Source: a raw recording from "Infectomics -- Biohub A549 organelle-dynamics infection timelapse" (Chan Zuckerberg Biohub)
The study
Live A549 human lung adenocarcinoma cells carrying a fluorescent organelle reporter are imaged in 3D over time on Mantis, a combined label-free and light-sheet microscope, uninfected or after Zika or dengue virus. With this marker, 12 uninfected and 12 dengue fields are listed.

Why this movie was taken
It is one field among many in a survey of organelles during infection, not chosen for what it shows. Well B2 received dengue virus at MOI 5. Top panel: TOMM20, a mitochondrial marker (green). A viral sensor (magenta) is listed, but this well shows only background there, so its cells appear to lack it; no channel reports which cells are infected. Bottom panel: label-free phase of the same field, one plane. 50 frames, 28 min apart, from 4.5 to 27.37 h after infection (taking the archive's hours post perturbation as the first frame); 0.189 µm per pixel. Fluorescence is a projection that may not span the cells' whole depth, shown with gamma 0.7; the brightest parts can saturate. Bleaching, drift and focus are uncorrected. Fields of one well may overlap.

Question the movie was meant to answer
Do the mitochondria and the appearance of the cells change over about a day after dengue virus is added, and if so how and when?

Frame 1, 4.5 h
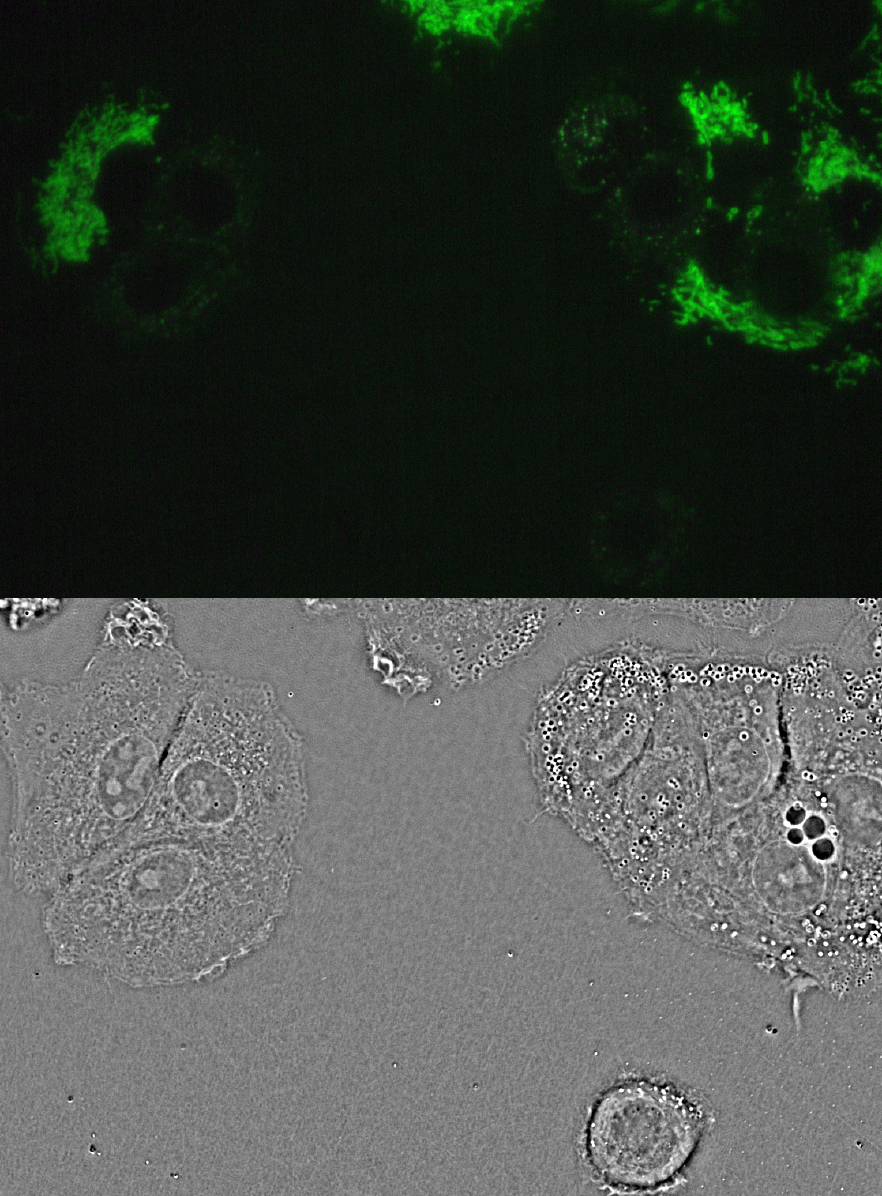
These A549 lung epithelial cells rely on a mitochondrial network that is constantly reshaped by fusion, fission and transport along microtubules. TOMM20, a receptor of the outer-membrane protein import complex, outlines that network. Dengue virus enters by endocytosis and copies its RNA on remodelled ER membranes. In other work it has been reported both to elongate mitochondria, by blocking DRP1-driven fission (PMC12469820), and to impair fusion in A549 cells, by cleaving mitofusins (PMC4696832), so either direction is possible here. MOI 5 makes infection of many cells likely, but nothing in this field shows which are infected.

At 4.5 h, probably before much viral protein has built up, the cells look intact. They are spread in small islands, with smooth oval nuclei and clear nucleoli. Reporter-bright cells hold dense short rods and tubules packed to one side of the nucleus, as in the crescent in the left-hand trio. Its two neighbours are almost dark, which most likely reflects uneven reporter expression rather than missing mitochondria, so only the bright cells can be read for network shape. The right-hand island carries many refractile granules, probably lipid droplets or endolysosomes, and a cluster of large vacuole-like bodies. Its faintest cells show mainly dots that also glow in the other channel, so these are probably autofluorescent granules rather than fragmented mitochondria. A lone cell below is rounded, perhaps poorly attached or near division. This variation already exists, so it cannot simply be credited to the virus.

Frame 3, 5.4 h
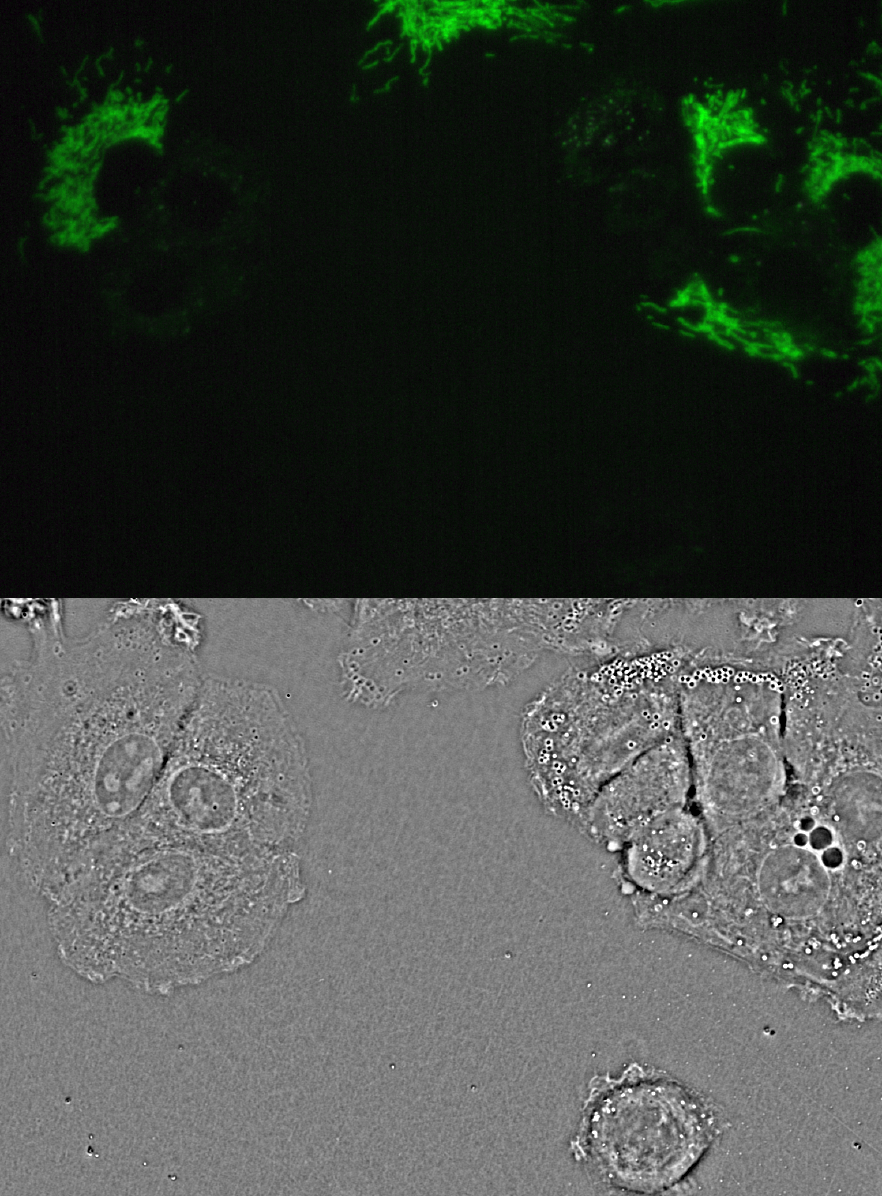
One cell in the right-hand island most likely divides. At 4.5 h it was flat with a visible nucleus. By 5.0 h it has rounded and pulled away from its neighbours, leaving dark gaps, and by 5.4 h two smaller bodies with blebs at the margin occupy its place. That speed fits mitosis and cytokinesis, although no chromosomes are resolved, and it argues against an early block on cell division here. The cell is reporter-dim, so its mitochondria cannot be followed. The lone cell stays round but ruffles its edge without dividing, which makes poor attachment likelier than mitosis.

In the bright cells, more separate tubules now reach outward from the perinuclear mass, notably in the left-hand crescent, the upper cell and the lower edge of the right island. This probably reflects microtubule transport and cell spreading. A focal shift toward the thin periphery could also contribute, as the dim cells fade at the same time. The tubules stay intact, with no fragmentation.

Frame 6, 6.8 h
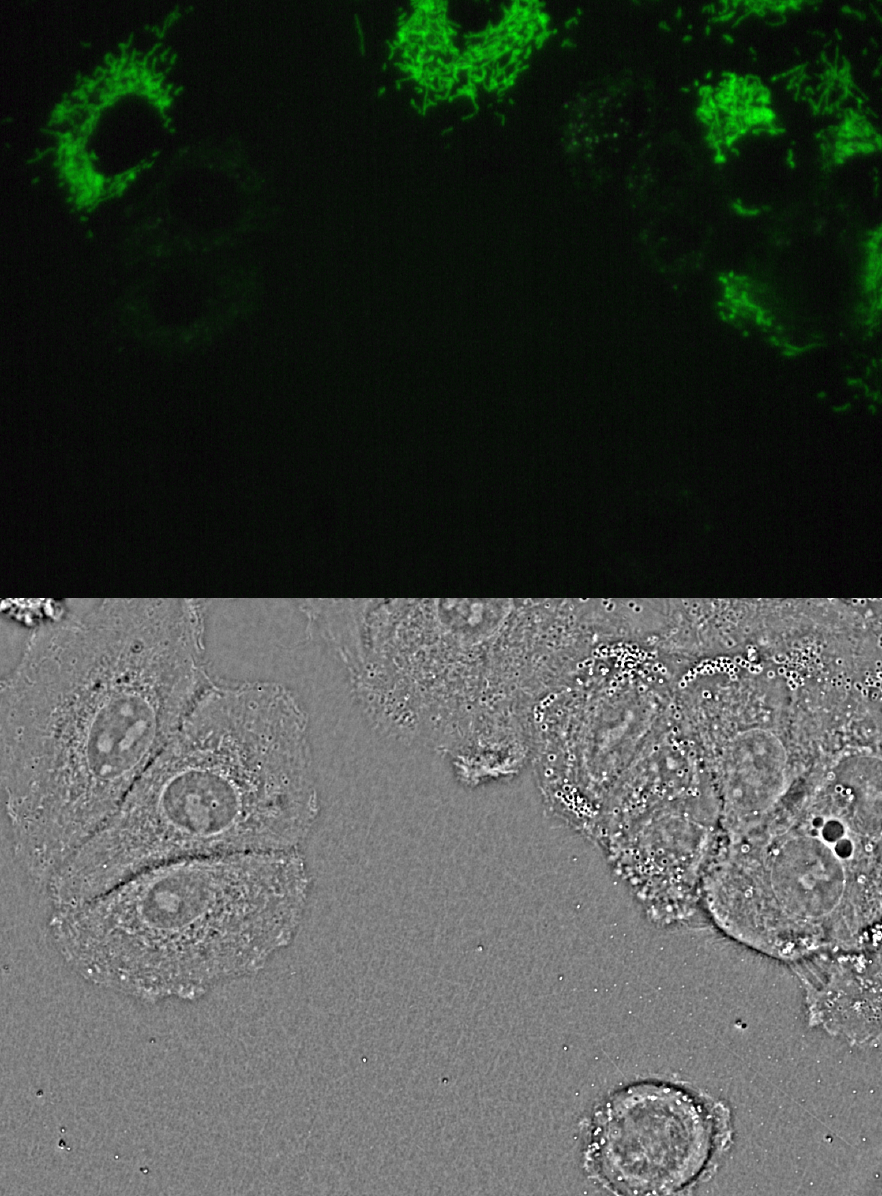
The division is now better supported: the two bodies left by the rounded cell have flattened by 5.9 to 6.4 h into separate cells, and the dark gaps around them have closed. The daughters are rebuilding adhesions normally, although they are granule-rich and too reporter-dim for their mitochondria to be read.

Their bright neighbour at the island's lower edge instead pulls in its margin, mostly between 6.4 and 6.8 h, leaving a steep, curved border and fine strands that look like retraction fibres. Its mitochondria, long curved tubules at 6.4 h, gather into a smaller patch of shorter-looking pieces. Actomyosin contraction probably carried them inward, so this is not clear evidence of fission. The large nucleus with nucleoli beside that patch probably belongs to a reporter-dim neighbour, as the surrounding cytoplasm is almost dark, and no clear nucleus can be assigned to the retracting cell. Early mitotic rounding is therefore possible, as is simple contraction.

The upper cell crawls into view behind a ruffling front, its short rods now cupping the nucleus. In the left-hand trio, the boundary above the lowest cell sharpens, probably through junctional tension. Nothing here is distinctly viral.

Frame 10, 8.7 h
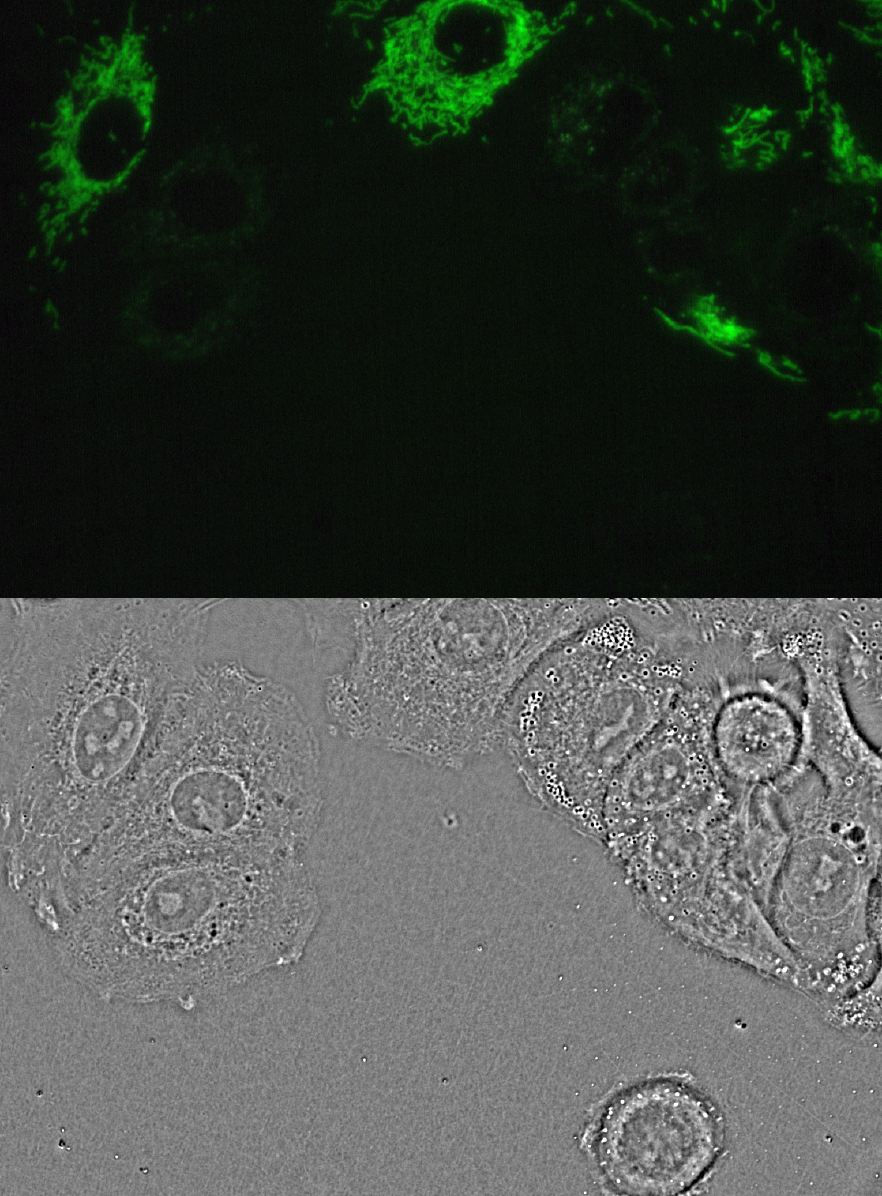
The bright cell at the right island's lower edge most likely divides, its contracted margin leading straight into cytokinesis. By 7.3 h two blebbing bodies sit beside its large-nucleated, reporter-dim neighbour and the TOMM20 signal nearly vanishes, probably because rounding lifted the mitochondria out of the projected depth. By 7.8 h both bodies have flattened and two mitochondrial groups are visible, so both daughters probably inherited mitochondria. The lower daughter now holds long tubules along its edge.

Just above, a bright cell rounds between 8.2 and 8.7 h, losing its clear nuclear outline and perinuclear crescent for separate short tubules scattered across the body. This fits mitotic entry, when CDK1 is known to activate DRP1-driven fission, so it is weak evidence for viral fragmentation.

The upper and left-hand bright cells keep tubular networks, now wrapping more of their nuclei. Cell cycling apparently continues, though these cells' infection status is unknown.

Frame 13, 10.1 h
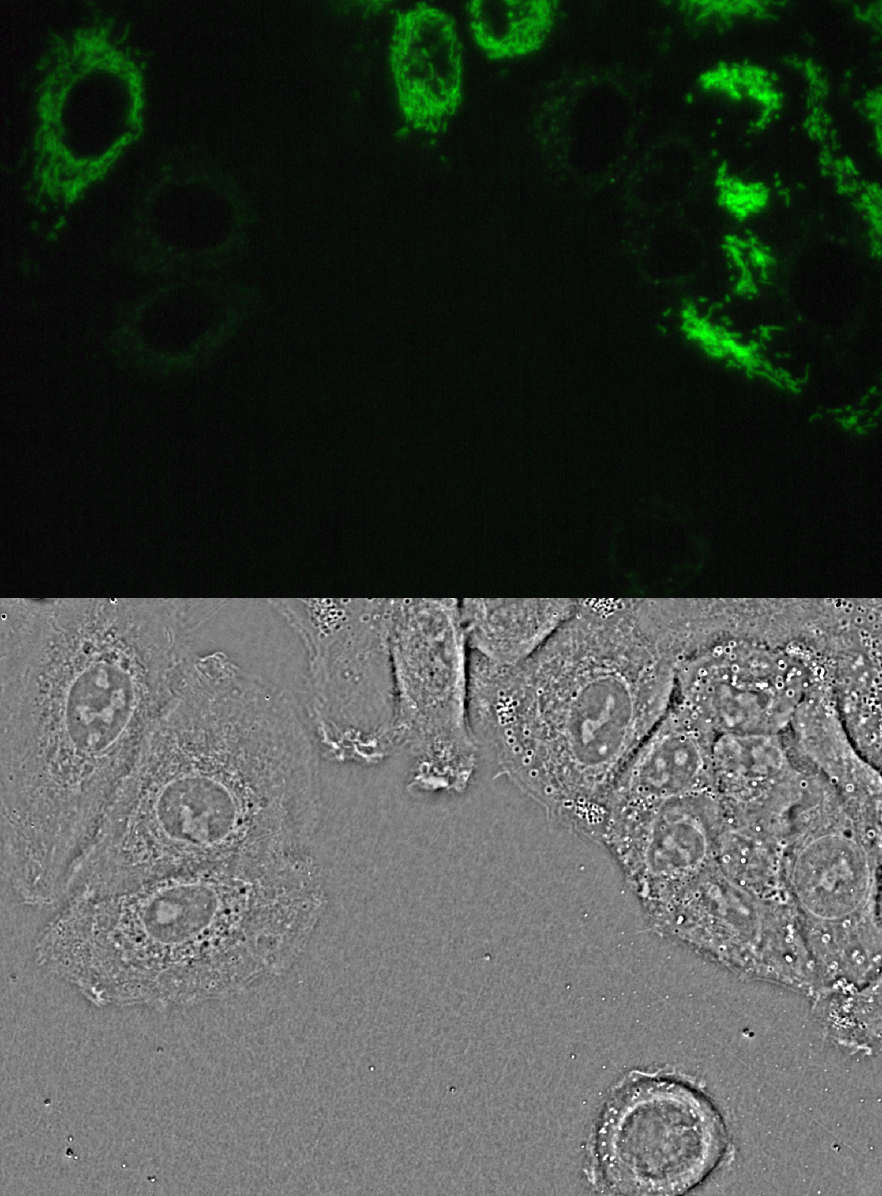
The bright cell that rounded by 8.7 h completes division, so its scattered short tubules are best read as mitotic rearrangement rather than viral fragmentation. By 9.2 h two smaller bodies lie one above the other, each holding a ring of TOMM20-labelled mitochondria. By 10.1 h both have flattened, show nucleoli again, and hold dense mitochondrial patches beside their nuclei. Below them, the probable upper daughter of the earlier division shows a round web of tubules at 9.6 h, then a looser cluster.

The upper cell most likely divides too. At 9.2 h it is still spread, but its nuclear outline and nucleoli are no longer visible and tubules blur the edge of the nuclear space, as in mitotic entry. At 9.6 h two touching round bodies replace it, with what look like retraction fibres below. By 10.1 h two bright cells are respreading, one on a ruffling foot. The frame edge, which cuts the cell off, leaves some doubt.

The left-hand bright cell draws its outlying tubules closer to the nucleus, probably by transport or retraction. None of this is distinctly viral, and division continues in cells of unknown infection status.

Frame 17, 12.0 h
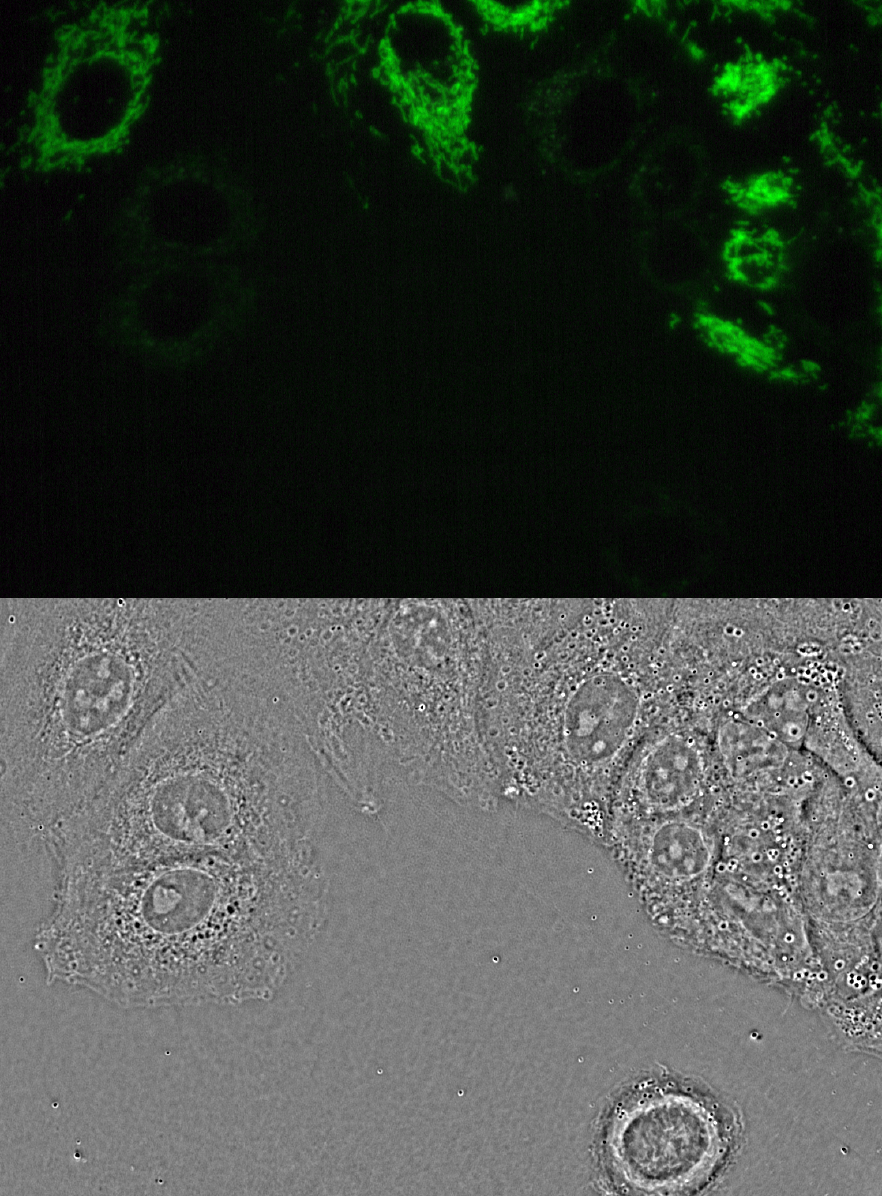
The probable daughter cells at the upper edge finish respreading after division. The nearer one was narrow at 10.1 h, flanked by dark gaps. By 12.0 h it lies flat against its neighbours, its ruffling foot replaced by a broad, thin margin. Its mitochondria spread with it: the compact ring round the nucleus opens mostly between 10.6 and 11.5 h into long tubules reaching into the new cytoplasm. Microtubule transport and post-mitotic fusion probably both contribute, though flattening also makes tubules easier to resolve. This recovery fits the division reading, and nothing suggests that fusion is blocked in this cell.

In the right island, the recently divided cells keep tubular networks. One cluster shifts between clump, web and ring, while the lower daughter's tubules loosen and then bundle again. The left-hand cell's outlying tubules also extend again by 11.5 h, so the inward draw at 10.1 h was a reversible fluctuation, not a trend. The lone cell stays rounded. At 12 h there is no sustained fragmentation or obvious cytopathic effect.

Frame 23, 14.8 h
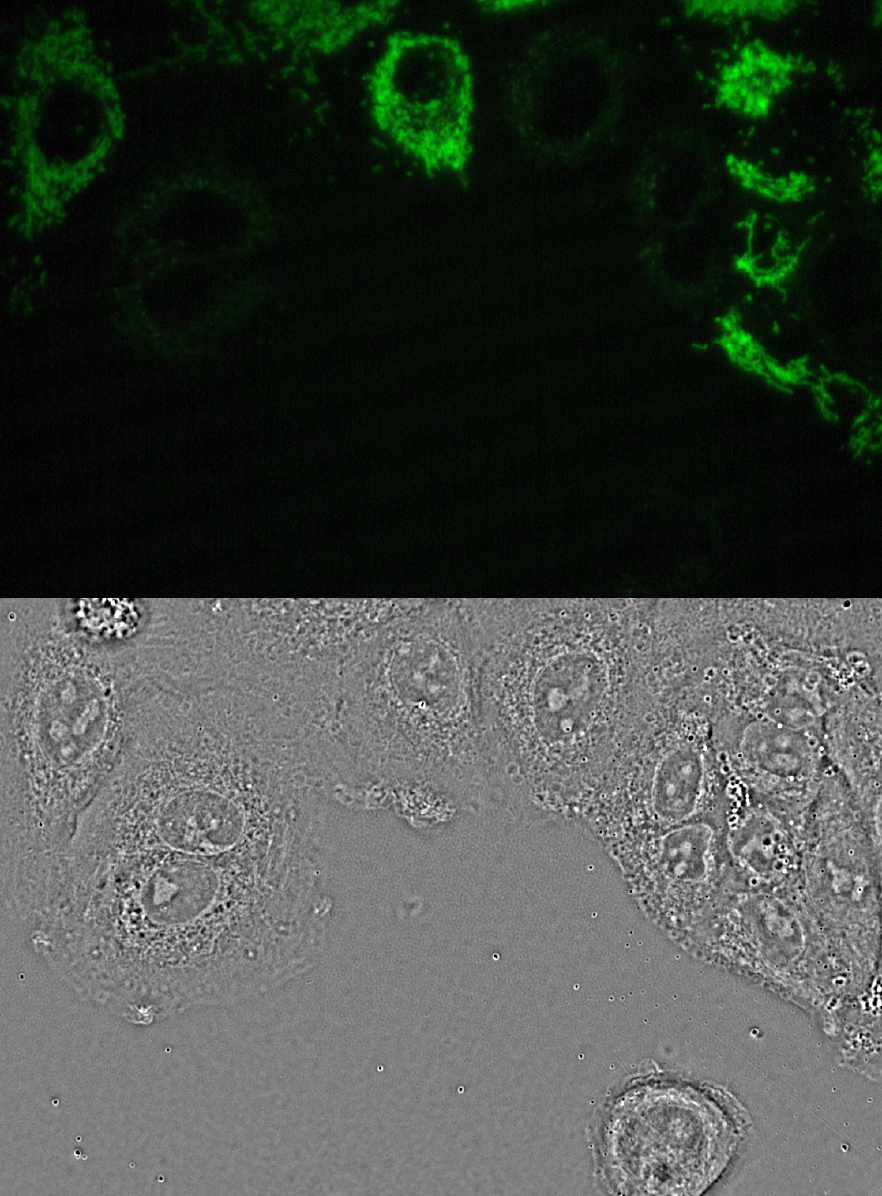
Mitochondria now change in opposite directions in different cells, which argues against one field-wide viral effect. In the right island, TOMM20 signal in one recently divided cell opens from a round web at 12.9 h into separate long, curved tubules from 13.8 h. The lower daughter's bundle loosens, and by 14.8 h it sends tubules along the island margin. This fits continued spreading, transport and probably fusion, with no sign of fragmentation.

The upper cell does the reverse: between 12.4 and 14.3 h its outlying tubules draw into a dense collar round the nucleus. Cell reshaping with inward transport could explain this. Perinuclear clustering is also reported in infected cells, but one cell of unknown status cannot decide. A ruffle forms along the free edge in front of it by 14.8 h, but the thin sheet there may belong to a dimmer bright neighbour whose tubules come in from the upper edge, so it need not mean that the upper cell itself is migrating. The left-hand bright cell narrows, and its network stretches along its length.

A dark, granular rounded body appears at the upper edge only at 14.8 h. It could be a dying or mitotic cell, or one drifting past.

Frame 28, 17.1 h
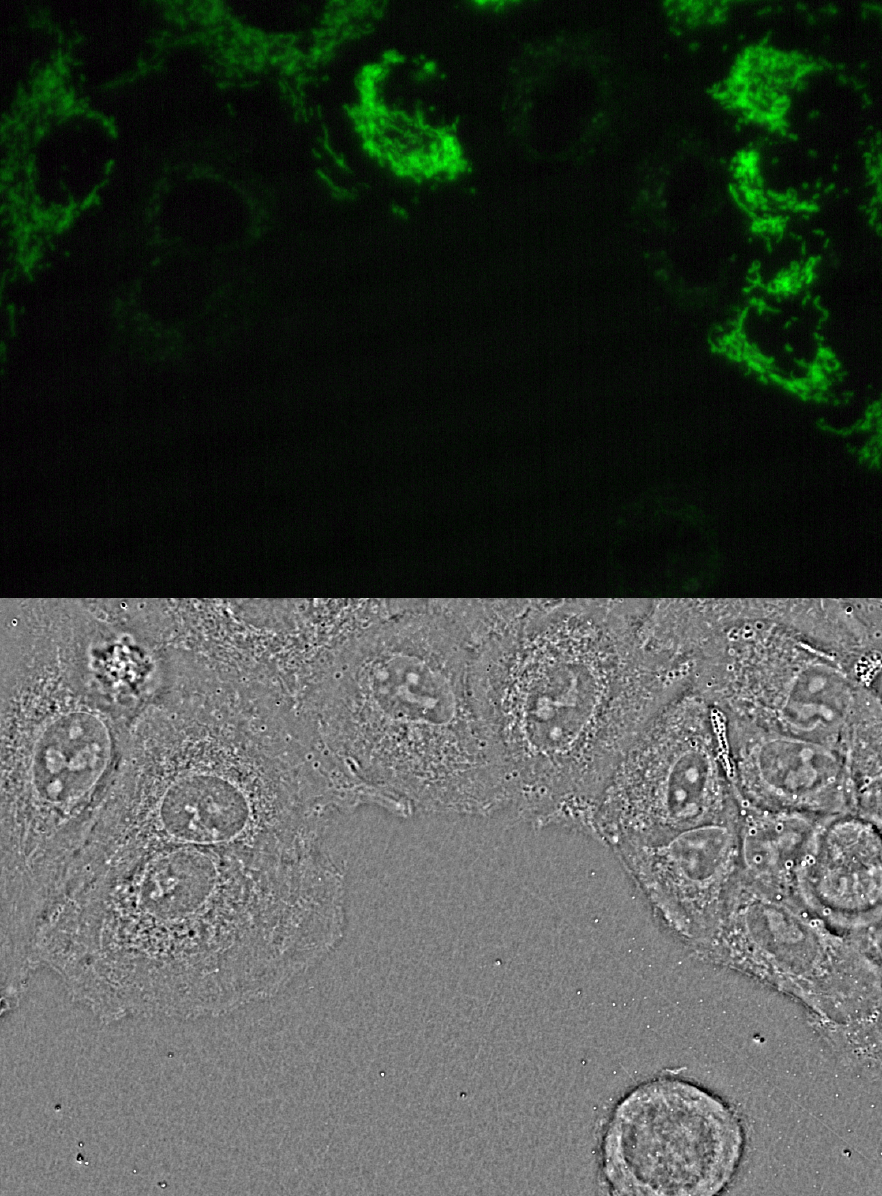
Another cell in the right island most likely enters mitosis. It is the large-nucleated, reporter-dim cell at the island's right: flat at 16.2 h, it turns granular and loses its nuclear outline by 16.6 h, and by 17.1 h is round with a bright rim among flat neighbours. It has not yet divided, but it suggests that cycling persists at 17 h.

The upper cell polarises its mitochondria. From 15.2 h its closed collar opens into a dense crescent on the side of the nucleus facing the free edge. Microtubule transport or nuclear repositioning could do this, so viral clustering is not required. Below it, a dimmer bright neighbour from the upper edge sends separate tubules into cytoplasm it extends along the free margin, where the ruffle has given way to a smoother border.

In the right island, the middle cell's tubules shift between ring, branches and clump, while the lower daughter's edge bundle spreads round its nucleus, mostly after 16.6 h. Both keep tubules, with no sustained fragmentation.

The dark granular body neither divides nor respreads and stays over the left-hand cells, making mitosis unlikely; it is probably a dead cell or fragment.

